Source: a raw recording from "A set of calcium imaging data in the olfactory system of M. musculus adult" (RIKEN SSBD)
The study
In vivo two-photon GCaMP imaging of the adult mouse olfactory system (sensory neurons, their axon terminals in glomeruli, and mitral/tufted cells), comparing activity during nasal airflow and during odors at several dilutions.

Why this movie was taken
It is trial 1 at airflow rate 100 (probably mL/min) in olfactory bulb field anterior4; the same field was also filmed at rates 50 and 300, in repeated trials, so that flow rates and repeats can be compared. The signal is from mitral/tufted cell dendrites in glomeruli; the GCaMP variant is not recorded. Both panels show the same 509 x 509 µm field, 1.99 µm per pixel. Left: fluorescence (gray, fixed contrast, lightly smoothed). Right: dF/F against the mean of 0-9 s, 4 µm blur: black no change, red +30%, yellow +80%, white +150% or more, blue -25%, cyan -50%. 104 frames, 0.429 s apart, 3-frame running mean, 0.0 to 44.2 s of a 45 s recording. Airflow times are not recorded; onset at about 13 s is inferred from other sampled trials, and offset is unknown. No motion or bleaching correction; single sniffs cannot be resolved, and fast flicker or banding may be aliasing.

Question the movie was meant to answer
Does fluorescence in the mitral/tufted dendrites change during nasal airflow at this rate, and if so where, when and in which direction?

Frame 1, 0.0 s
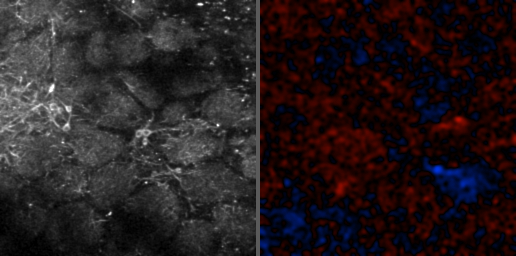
Each rounded patch of faint neuropil is a glomerulus, where olfactory sensory axons expressing one receptor type release glutamate onto the apical dendritic tufts of that glomerulus's own mitral and tufted cells. Periglomerular and short-axon cells, which are not identified here, normally shape this transfer by inhibition. GCaMP reports calcium that enters the tufts through synaptic receptors and voltage-gated channels, so it follows activity with a lag. Darker gaps separate the glomeruli, and a few bright cell bodies with branching processes sit between them; at this depth they are probably superficial or external tufted cells. Sensory neurons in other work respond to air pressure as well as odor, so nasal airflow alone may drive some glomeruli, while lateral inhibition may quiet others.

No airflow is expected yet, and most glomeruli stay near their baseline. They are not all silent or synchronized, however: one glomerulus lies below its own 0-9 s mean, together with a cell body and dendrites at its edge, while dendrites bordering the glomerulus above are slightly raised. The shared dip suggests that this cell belongs to that glomerulus and that its tuft is in a lull between spontaneous bouts. Because the reference includes later baseline, the dip does not by itself show inhibition.

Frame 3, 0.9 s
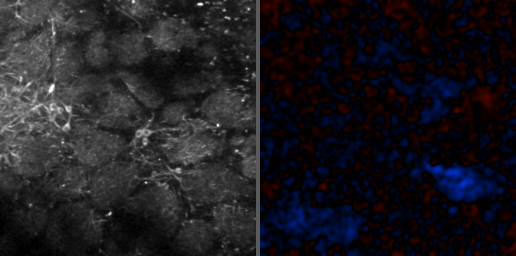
The glomeruli are still drifting independently before airflow. The glomerulus that began below its mean, with the cell body and dendrites at its edge, stays low for the whole interval, which strengthens the idea that they share one input. Two adjoining glomeruli in the dim lower-left part of the field sink further below their means, and a small one above the centre-right glomerulus stays low too. The raised dendrites bordering that centre-right glomerulus fall back to baseline, as does the weak elevation over the central glomeruli.

Falling calcium within glomerular outlines fits tufts whose spontaneous glutamate input has paused, leaving pumps and exchangers to clear calcium while GCaMP decays over hundreds of milliseconds. Active inhibition by periglomerular cells could look the same. The weaker, field-wide decline also crosses the gaps between glomeruli, so early bleaching or a laser or focus settling may contribute. None of this can be credited to airflow yet.

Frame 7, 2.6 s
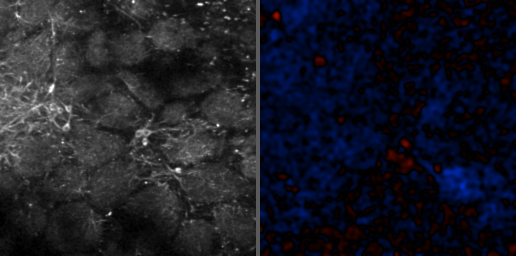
The glomeruli are still active independently before airflow, and the cells between them now part company with their neighbours. The low glomerulus stays about 8-9% below its mean with little change in depth or extent, so its tuft drive has not yet returned, while the bright cell body at its edge rises from below to slightly above its own mean by 2.6 s. That weakens my suggestion that cell and tuft share one input; the soma may have fired on its own, or be driven through another glomerulus. A cell in the central juxtaglomerular cluster and processes beneath it also rise, mostly in the last frames. External tufted cells burst intrinsically in other work, so spontaneous spiking that opens voltage-gated calcium channels is plausible.

The two lower-left glomeruli return toward baseline, consistent with a passing lull. Across the upper-left field, slight elevation gives way to a shallow, progressive decline that ignores glomerular borders. This could be a shared fall in network drive, but a small focus shift could also explain it.

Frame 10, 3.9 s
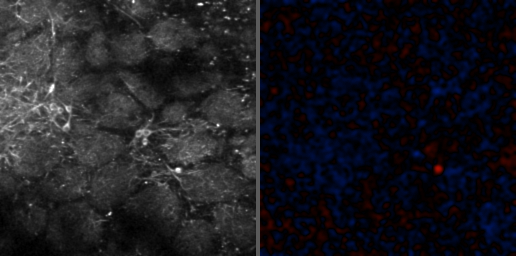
The low glomerulus is coming out of its lull: its tuft dip shrinks steadily and is almost gone by 3.9 s, while the cell body at its edge climbs further above its own mean. Both are now rising, with the soma ahead, which partly restores the idea that they are linked. An external tufted cell that fires first could help re-excite its glomerulus, as in other work, but the timing alone cannot show this. The glomerulus below and to its right stays slightly low, so recovery is not uniform.

The central juxtaglomerular cell and the processes beneath it fade after 3.0 s, as expected when a brief burst ends and calcium is cleared. A weak rise then appears in the neuropil just above the bright soma.

The shallow upper-left decline also lifts, across glomerular borders. Bleaching would not reverse, so a shared fluctuation in drive or a small focus shift is likelier. All of this still precedes the expected airflow.

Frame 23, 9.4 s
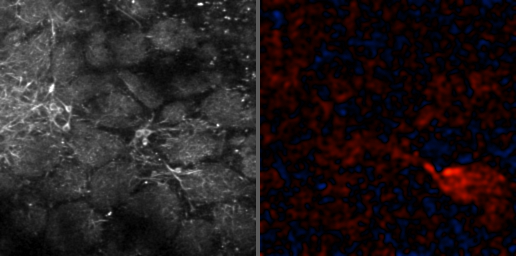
The low glomerulus now enters a sustained bout of activity, about 4 s before the expected airflow. Its tuft rises diffusely by 5.6 s, climbs to about +10% by 7.7 s, then more slowly to about +13% at 9.4 s, modest but confined to one outline. Dendritic branches at its edge join by 6.9-7.7 s and reach about +20%, and weaker signal extends along processes toward the central juxtaglomerular cluster. The likely cause is renewed glutamate drive, sustained by recurrent excitation among that glomerulus's mitral and tufted cells, with spikes opening calcium channels along the dendrites.

The bright soma has returned to baseline by 4.7 s. It flickers up briefly near 6.4-7.3 s but sinks below its mean again while the tuft keeps climbing, so it is unlikely to be driving this bout. A focus shift could alter soma and dendrite brightness, but hardly a rise filling one glomerulus. The centre-right neighbour stays near baseline; smaller rises elsewhere are weak or transient.

This bout raises the 0-9 s mean, so the earlier "lull" was partly an effect of the reference.

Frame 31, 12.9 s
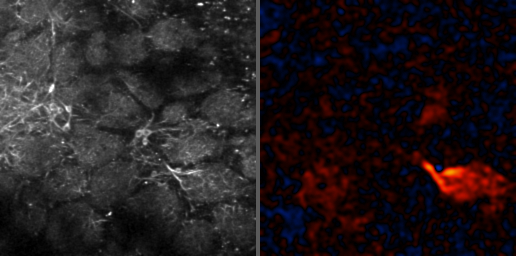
The active glomerulus keeps up its bout and strengthens it, with the gain now concentrated in its dendrites. The tuft brightens only gradually, while the branch along its upper edge and the thick process along its side climb clearly from 11.2 to 12.9 s. Continued glutamate drive plus more spiking, which opens calcium channels along the dendrites, would probably explain this. A small spot at the bright soma falls below its mean as these branches rise; inhibition is possible, but a slight shift of such a bright structure would look similar. The weaker signal toward the central juxtaglomerular cluster largely fades by 10.7 s.

Other glomeruli now act on their own schedules. The centre-right neighbour rises briefly at 11.6 s and is back near baseline by 12.9 s, while the small glomerulus above it and a lower-left one gain weak rises that persist. These begin just before the inferred onset, so they could be spontaneous or the first sign of slightly earlier airflow.

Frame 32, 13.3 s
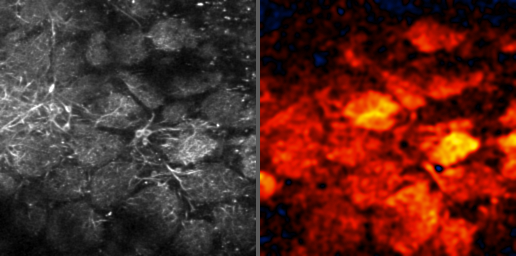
Many glomeruli now switch on together, as expected if airflow has reached the nose and sensory axons are releasing glutamate onto mitral and tufted tufts. Within one 0.43 s step the centre-right and central glomeruli rise by about 55% on average and 75% in their cores, a branching dendrite in the central one stands out, and much of the lower and left field climbs more weakly. The same set of glomeruli switches on within about half a second of this moment in three repeat trials, so the surge is locked to the stimulus rather than spontaneous. Mechanosensitive sensory neurons are a likely source, since airflow drives a subset of sensory axons in other work (PMC13116878), though residual odor in the air is possible.

Recruitment is selective: the upper-left field stays near baseline, and the small glomerulus above the centre-right one merely keeps its weak earlier elevation, so that rise was probably not an early airflow response. The glomerulus that was already active adds a little to its tuft (about +17 to +24%) while its upper branch stays level. It is not suppressed at onset; its small gain could be added drive or out-of-focus light from brighter neighbours.

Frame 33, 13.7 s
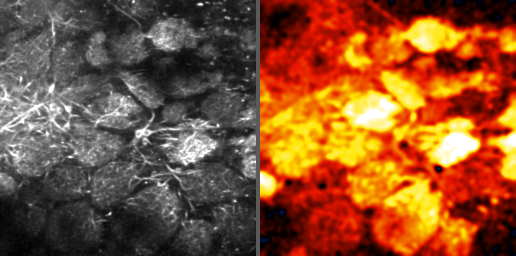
The airflow response is still building and recruiting more glomeruli, so sensory input is probably outpacing any inhibition in most of the field. The central and centre-right glomeruli climb to about +120% overall and +150% or beyond in their cores, with the branched dendrite in the central one still among its strongest parts, as glutamate entry and dendritic spiking would add up. Left glomeruli reach about +75% and lower ones about +60%, and the small lobed glomerulus in the upper field lights mainly along its curved rim, suggesting that only some of its tufts are strongly driven. Running averaging and indicator lag stretch this rise.

The upper-left field, which I called unrecruited, now gains roughly 25%; it was late or weak, and its diffuse spread may include out-of-focus neuropil. The small glomerulus above the centre-right one is recruited late too, jumping to about +40%.

The glomerulus with the earlier bout splits internally: its tuft edges up to about +27%, while its bright upper branch begins to fade. Fresh input to the tuft together with fewer spikes in the output dendrite would fit, but part of the tuft gain may again be out-of-focus light.

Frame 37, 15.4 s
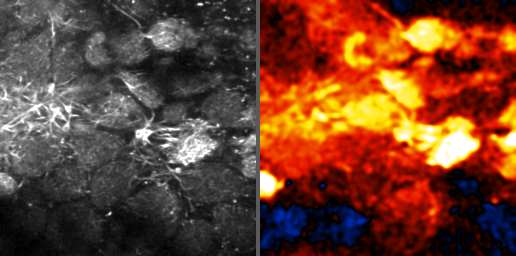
The airflow response peaks and then splits: some glomeruli hold their activity while others lose it within about a second. Recruitment crests around 14.2-14.6 s, when the central, centre-right and upper-right glomeruli reach +150% or more and the left field joins strongly. By 15.4 s the central glomerulus has dropped to about +85% and the left and lower ones to about +15-50%, while the centre-right and small left-edge glomeruli stay high. Adapting sensory input, presynaptic inhibition and feedback from periglomerular cells could each cause such uneven decay.

The central juxtaglomerular cell brightens late and stays bright with the dendrites reaching into the centre-right glomerulus, so that is probably where its tuft lies.

The glomerulus with the earlier bout holds near +26% until 14.2 s, then falls to baseline by 15.4 s, and its branches with it. It also drops at this moment in three repeat trials, to 6-16% below baseline, so airflow first adds to this glomerulus and then ends its activity. The lowest corner glomeruli sink about 5-10% below baseline. These dips recur in the repeats and the tissue has moved only about 0.2 µm, so lateral inhibition or withdrawn background input is likelier than movement or chance.

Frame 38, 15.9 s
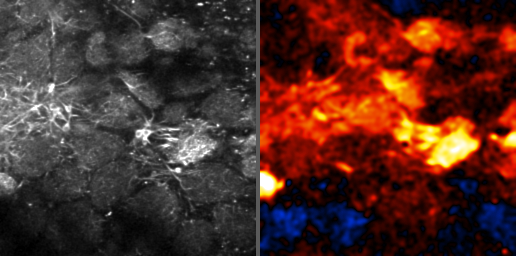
Most glomeruli are now losing their airflow response, while a minority keep it going. The central glomerulus falls from about +85 to +42% and the left dendritic field from +51 to +26% within one 0.43 s step, and the lobed glomerulus's rim fades similarly. A fall this fast suggests that drive to these tufts has dropped sharply, leaving pumps and exchangers to clear calcium. Airflow has probably not ended: at the higher flow rate this same field stays active until about 24 s. Sensory adaptation or inhibition is therefore likelier than loss of the stimulus.

The centre-right glomerulus dims by about a quarter, and the small left-edge one keeps a core near +150%. The central juxtaglomerular cell and its dendrites also stay high, which further supports their link to the centre-right glomerulus.

Two cells go the other way. The bright soma at the lower edge of the centre-right glomerulus climbs to about +40%, and a thick dendritic segment or soma in the left field turns up again after fading from its first peak. Rising while the neuropil empties, both are probably spiking late in the response.

The dips in the lowest glomeruli barely change as their neighbours fall, so they do not simply mirror the excitation.

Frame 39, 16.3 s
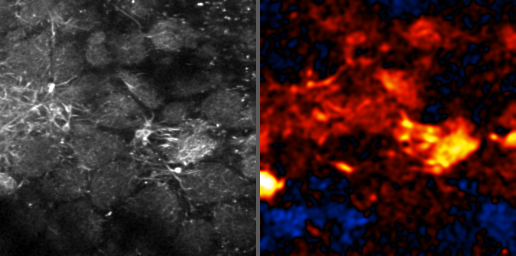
The airflow response is now collapsing even in glomeruli that had held on, so the split between brief and sustained responders is partly one of timing. The centre-right glomerulus loses its near-+150% core and falls to about +80%, with its dendrites and the central juxtaglomerular cell dimming alongside, as linked compartments should. The central, left and upper-right glomeruli drop to roughly +10-20%, and the upper-left field is back at baseline. Such a shared decline fits less sensory drive, with calcium clearance and GCaMP decay setting the pace; adaptation or inhibition could be the cause. Only the small left-edge glomerulus keeps a core near +150%.

Some cells outlast or oppose the fading neuropil. The bright soma at the lower edge of the centre-right glomerulus climbs to about +55% and the thick left segment gains too, so both are probably still spiking. A juxtaglomerular soma above the left dendritic field holds its brightest signal, while a process leading toward the lobed glomerulus's rim loses some, as thinner compartments should.

The dips in the lowest glomeruli persist. They recur in repeat trials, so they belong to the airflow response, but whether inhibition or lost background input produces them is open.

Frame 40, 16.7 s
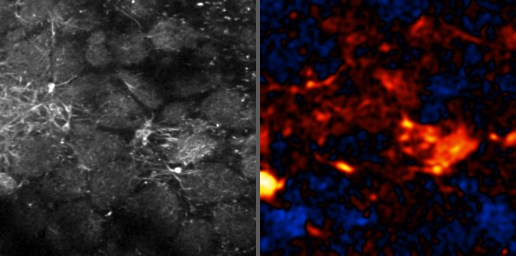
Sensory drive to most glomeruli has probably not returned, and the airflow response keeps draining from their tufts. The centre-right glomerulus falls to about +30%, with a core near +45%, and the central, left and upper-right ones approach baseline. The upper-left field, the neuropil beneath the left dendrites and the small glomerulus above the centre-right one now sit a few percent below their 0-9 s means. Such undershoot could reflect lingering inhibition or loss of spontaneous input, though a small focus shift could contribute. The small left-edge glomerulus has now begun to fall, to about +95%, but far more slowly than the others, so its own axons probably remain partly active.

Cell bodies and thick dendrites no longer follow the tufts. The bright soma at the centre-right glomerulus's lower edge climbs past +60% and the thick left segment past +50%. Slow clearance can delay a fall but cannot produce a rise, so these cells are probably still being driven or firing on their own. A spot in the central juxtaglomerular cluster, near +80%, and the soma above the left field only dim, which slow clearance from compartments with low surface-to-volume ratio would explain.

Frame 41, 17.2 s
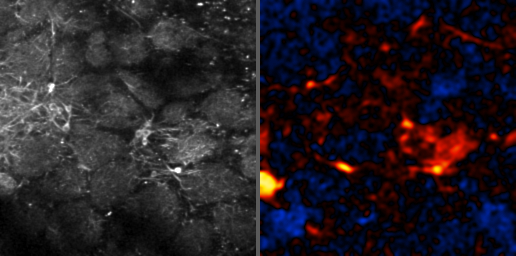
Calcium keeps draining from most tufts at a steady fractional rate, as clearance and GCaMP decay finish what the loss of drive began. The centre-right glomerulus loses almost half its remaining signal in this step, from about +30 to +17%, and the central one is close to baseline. The small left-edge glomerulus falls only from about +95 to +80%, too slowly for clearance alone, so its input probably tapers rather than stopping.

The undershoot becomes clearer as the excitation fades: the small glomerulus above the centre-right one and its upper neighbour sink about 5-9% below their means. These dips form coherent patches and recur in repeat trials, which argues against a uniform focus shift. Lingering inhibition or paused input could each explain them. In other work, suppressed mitral/tufted calcium mostly came with reduced glutamate release onto the same dendrites (PMC8059884), so reduced sensory input deserves equal weight.

The bright soma at the lower edge of the centre-right glomerulus and the thick left segment level off at their late peaks, about +65% and +50%. Holding there against clearance needs continued calcium entry, so both are probably still firing, while the spot in the central juxtaglomerular cluster keeps fading.

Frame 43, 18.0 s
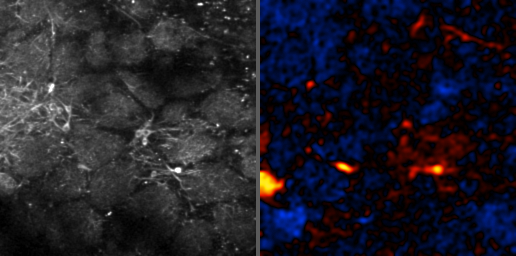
The airflow response is ending in the centre-right glomerulus, whose tuft slides from roughly +17% to about +5%, with the larger step first. That decelerating fall fits calcium clearance and GCaMP decay after drive has stopped. The central glomerulus is back at baseline, and the upper-left field sinks to about 5% below its mean. Airflow times are not recorded, but at the higher flow rate this field stays active until about 24 s, so the air is probably still on and these tufts have adapted or been inhibited rather than lost their stimulus.

Cell bodies now differ more clearly. The soma above the left field and its process fade, as does the central juxtaglomerular spot, so slow clearance probably explains their delay. The bright soma at the centre-right glomerulus's lower edge stays above +60% along with its horizontal processes, while its oblique branch into that tuft dims. Thin processes should clear quickly, so it is probably still spiking; the same soma also lights late in repeat trials. The thick left segment holds near +50%.

The small left-edge glomerulus is still active, near +65%, but declining, and the dips above the centre-right glomerulus persist without deepening clearly.

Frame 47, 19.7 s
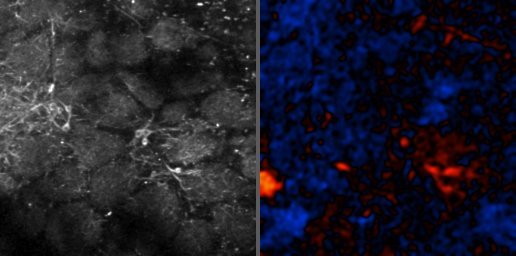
The last holdouts of the airflow response are now losing calcium. The small left-edge glomerulus falls from about +65% to near +38%, so its sustained input is waning too. The bright soma drops from about +60% to +15% and the thick left segment from about +50 to +17%, mostly after 18.4 s. Their late, shared fall suggests that both cells have stopped spiking at about the same time; thick compartments then clear over roughly a second.

The pre-airflow glomerulus, just below the bright soma, begins to stir as these cells fade. The branch along its upper edge climbs from about +5 to +17%, from 18.4 s on, and its tuft edges a few percent above baseline, as expected if its dendrites are starting a new bout. The centre-right tuft itself only drifts near baseline. A lower cell in the central juxtaglomerular cluster also brightens from 18.9 s as the spot above it fades, so it too may be entering a weak bout. The tissue moves less than 1 µm throughout, so opposite changes in adjoining structures are unlikely to be only a shift.

The glomeruli above the centre-right one remain about 10% below their means, so whatever lowered them outlasts the main response.

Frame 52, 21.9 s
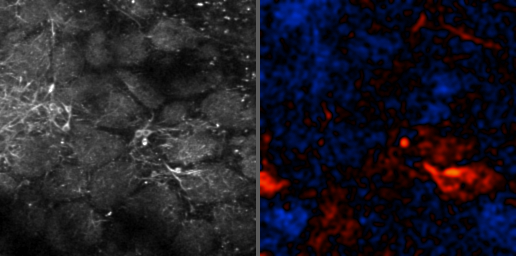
The glomerulus that had the pre-airflow bout is entering a second one, out of step with the fading airflow response. Its edge branches lead, reaching about +20% by 20.2 s and +35% by 21.9 s, while its tuft fills by about 21.0 s and reaches about +11%, still rising, with the upper branch strongest. That fits dendritic spiking with recurrent excitation spreading through its tufts, and a rise filling one glomerulus argues against a tissue shift. In repeat trials this glomerulus returns at other times or not at all, so a spontaneous cycle or release from inhibition is likelier than a fixed response to airflow.

The lower cell in the central juxtaglomerular cluster peaks around 20.6-21.0 s and then dims, with weak signal in processes beneath it, as expected of a brief burst. A lower glomerulus also gains weakly.

Calcium meanwhile clears from the left-edge glomerulus and the thick left segment, which returns to baseline. The dips above the centre-right glomerulus persist.

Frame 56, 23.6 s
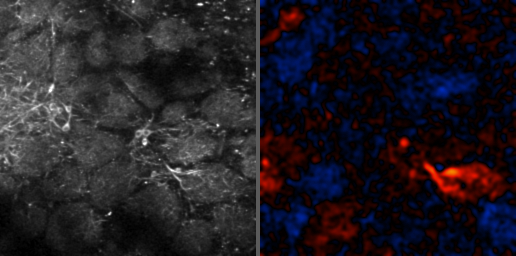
Glomeruli are again running on separate schedules, with no sign of a second field-wide drive. The glomerulus with the pre-airflow bout holds its second one: its tuft stays near +12-14% and its upper branch near +35%, so input or recurrent excitation must keep replacing the calcium being cleared. The centre-right glomerulus beside it slips from about +6% to near baseline over 22.7-23.6 s, so the two adjoining tufts have separate drive.

Toward the end, glomeruli that airflow had pushed down begin to recover. A tuft in the upper-left corner switches from below its mean to about +25% at its brightest, mostly between 23.2 and 23.6 s, and the dip in the lower-left corner starts to lift. At the higher flow rate this field's sustained response collapses between about 23.2 and 24.9 s, so airflow is probably stopping now, and its end would release these tufts from inhibition or restore their background input. Weak activity also appears in the neuropil above the fading left-edge glomerulus, while a glomerulus below the central one dips slightly.

The small glomerulus above the centre-right one returns to near baseline, but its upper neighbour stays low, so their suppression is not held by one shared, lasting source.

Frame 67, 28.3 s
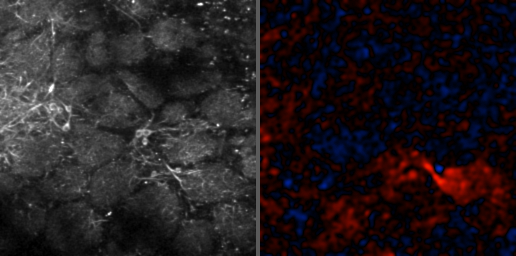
Airflow has probably just stopped, and the glomeruli it had suppressed rebound. A lower-left corner glomerulus that had been about 10% below its mean since 15 s climbs through baseline to about +10% by 26.2 s, then falls back; its neighbour strengthens to a similar peak near 25.7 s, and the upper-left field recovers from its shallow dip. The corner rebound and the general recovery come at this time in repeat trials too, so they are an off-response rather than chance. Relief from inhibition, or return of background sensory input, could produce them. The dipped glomerulus below the central one recovers by 26.2 s, and most of the long dip above the centre-right glomerulus is gone by 28.3 s.

The second bout in the pre-airflow glomerulus continues through this change. Its tuft stays near +15% until about 27.5 s and eases to +11% by 28.3 s, while its upper branch fades earlier, from about +38 to +16%. Glutamate input or recurrent excitation therefore tapers slowly, with output spiking perhaps falling first. From about 27 s a process arching from this glomerulus toward the cells below the central juxtaglomerular cluster brightens with the neuropil around it; dendritic spiking could explain the process, but the neuropil may be a separate weak bout.

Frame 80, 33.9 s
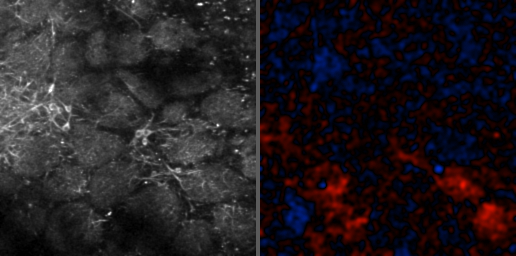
A new glomerulus begins its own spontaneous bout: the one below and to the right of the pre-airflow glomerulus, with a gap of quieter tissue between them. Its tuft shows patchy signal by 30.0 s, fills within its border by 30.9 s and reaches about +12%, with a core near +30%, at 33.0 s, then holds. That slow build fits gradually recruited glutamate drive and recurrent excitation, unlike the abrupt airflow onset. Repeat trials lack so clear a rise here, which supports a spontaneous origin.

The pre-airflow glomerulus declines unevenly: its tuft weakens to about +9% at 29.2 s, recovers to +13% at 30.0 s, then shrinks toward its core by 33.0 s. Lateral inhibition from the newly active neighbour is possible, but both are active at 30.9 s, so its bout may simply be ending. The arching process and surrounding neuropil fade by 29.2 s; one small spot there lasts until about 30.0 s, perhaps a cell or bouton still spiking.

In the lower-left field, two adjoining glomeruli strengthen from about 31-32 s while their neighbour stays at or just below its mean, again showing local, unsynchronized drive.

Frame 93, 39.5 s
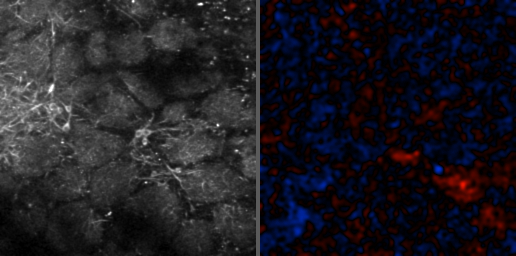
The lower-left glomeruli end their spontaneous bout, and a single cell nearby fires just before they fade. The upper of the two active tufts peaks at about 34.5 s, and both are at or slightly below baseline by 37.8-39.5 s, as expected when drive lapses and calcium is cleared. A compact body, probably a juxtaglomerular soma, starts to brighten at 33.9-34.3 s while that bout is still climbing, peaks near +85% at 36.0 s and is almost dark again by 37.8 s. A spike burst fits this isolated rise better than tissue movement. It lies closer to the left-edge glomerulus than to the active tufts, and most odor-responsive juxtaglomerular cells lie within about 20 µm of their own glomerulus in other work (PMC3578271), so it may well serve that glomerulus. If it is inhibitory it could still help end the bout, but its type is unknown.

Below the central juxtaglomerular cluster, a process or small tuft brightens from about 36.5 s, peaks near 39.0 s and then eases. The small glomerulus above the centre-right one has a weak bout, about +12% at 35-36 s, that largely fades by 38.6 s.

The pre-airflow glomerulus dims to about +4% at 36.5 s, keeping its core, and spreads outward again by 39.5 s, just as its lower-right neighbour wanes. Their earlier overlap means this need not be mutual inhibition. No field-wide response returns.

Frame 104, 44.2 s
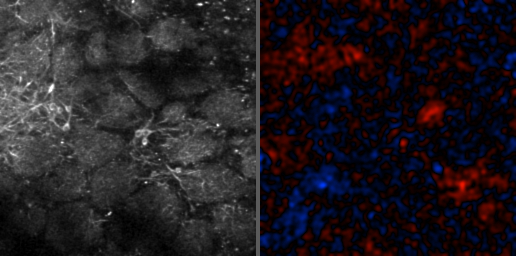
Glomeruli are still taking separate turns as the recording ends, with no second response like the one to airflow. The small glomerulus above the centre-right one starts a clear bout by 41.2 s, eases at 42.0 s and ends near +16%, with a brightest part above +20%; a rise confined to its outline points to its own renewed glutamate drive. The process below the central juxtaglomerular cluster is back near baseline by 40.3 s, so its activity was brief. The pre-airflow glomerulus dips to about +4% at 40.8 s, then keeps its core active near +7-8%. Its lower-right neighbour strengthens again around 41.2 s alongside that core, then fades, which further weakens mutual inhibition.

The lobed glomerulus and the one beside it rise weakly from 42.1 s, and by 44.2 s a faint elevation of roughly 6-8% spreads across the upper-left field. Late shared drive is possible, but so is a focus shift, since the spread crosses borders. The lower-left glomeruli remain unevenly below their means, probably through paused input or inhibition.

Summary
Olfactory sensory axons expressing one receptor type converge on each glomerulus and release glutamate onto its mitral and tufted dendrites. Calcium then enters through receptors and voltage-gated channels, and local interneurons can restrain it. Before the expected airflow (0-12.9 s), glomeruli drifted independently, and one below and right of the central cluster entered a modest bout from about 5.6 s. At 13.3 s many glomeruli switched on together. The response crested at 14.2-14.6 s, with the central, centre-right and upper-right tufts at +150% or more. Most collapsed from 15.4 to 16.7 s and the centre-right one by 18 s, while the small left-edge one declined slowly, from about +125% at 15.9 s to +40% near 20 s. As the tufts emptied, a bright soma and a thick left segment rose to a late peak at 16.7-18 s, then fell. Some glomeruli, including the one with the earlier bout, dropped to or below baseline, and several rebounded at 23.5-26 s, when airflow probably ended. Otherwise glomeruli again took separate turns from about 20 s, with no further field-wide response.

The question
Largely answered for direction, place and time. Fluorescence rises abruptly at 13.3 s in many glomeruli, strongest in the central, centre-right, upper-right and left-edge ones and weaker or later in the upper-left field, peaking near 14.4 s and largely gone by 18 s. Decreases of about 5-10% follow from 15 s in the lowest corner glomeruli and from 16.7 s above the centre-right glomerulus and in the upper-left field. Three repeat trials at this rate show the same rising glomeruli, similar dips and a similar recovery near 24-26 s, and the tissue moves less than 1 µm, so these changes are tied to the stimulus rather than chance or movement. At rate 300 much of the field stays active until about 24 s, so the early fall here is probably adaptation or inhibition during continuing airflow. Airflow timing is still inferred, there is no odor-free control, and inhibition cannot be told from reduced sensory input.

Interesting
First, the pre-airflow glomerulus gains slightly at airflow onset (about +17 to +26%), then loses its bout by 15.4 s, and in repeats it falls 6-16% below baseline at that time. Airflow seems to excite it briefly and then suppress it. I am confident of the sequence, not the cause: lateral inhibition is possible, but in other work suppressed mitral/tufted calcium mostly came with less glutamate input (PMC8059884). Imaging glutamate and calcium together, then blocking GABA receptors locally, would test it.

Second, glomeruli differ in how long they respond: the left-edge one is still near +80% at 17.2 s, when the central one has faded, and repeats agree. Its axons may adapt slowly or escape presynaptic inhibition. The difference is clear, its cause unknown. Imaging axon terminals and tufts together, with recorded airflow, would separate these.

Third, the bright soma below the centre-right glomerulus climbs from 15 to 17.2 s while that glomerulus drains, and it lights late in the repeats as well. It could be a cell driven by slower input, or one released from inhibition as the tufts quieten. The late timing is clear; the mechanism is a guess. Cell-type labelling and targeted recording would test it.

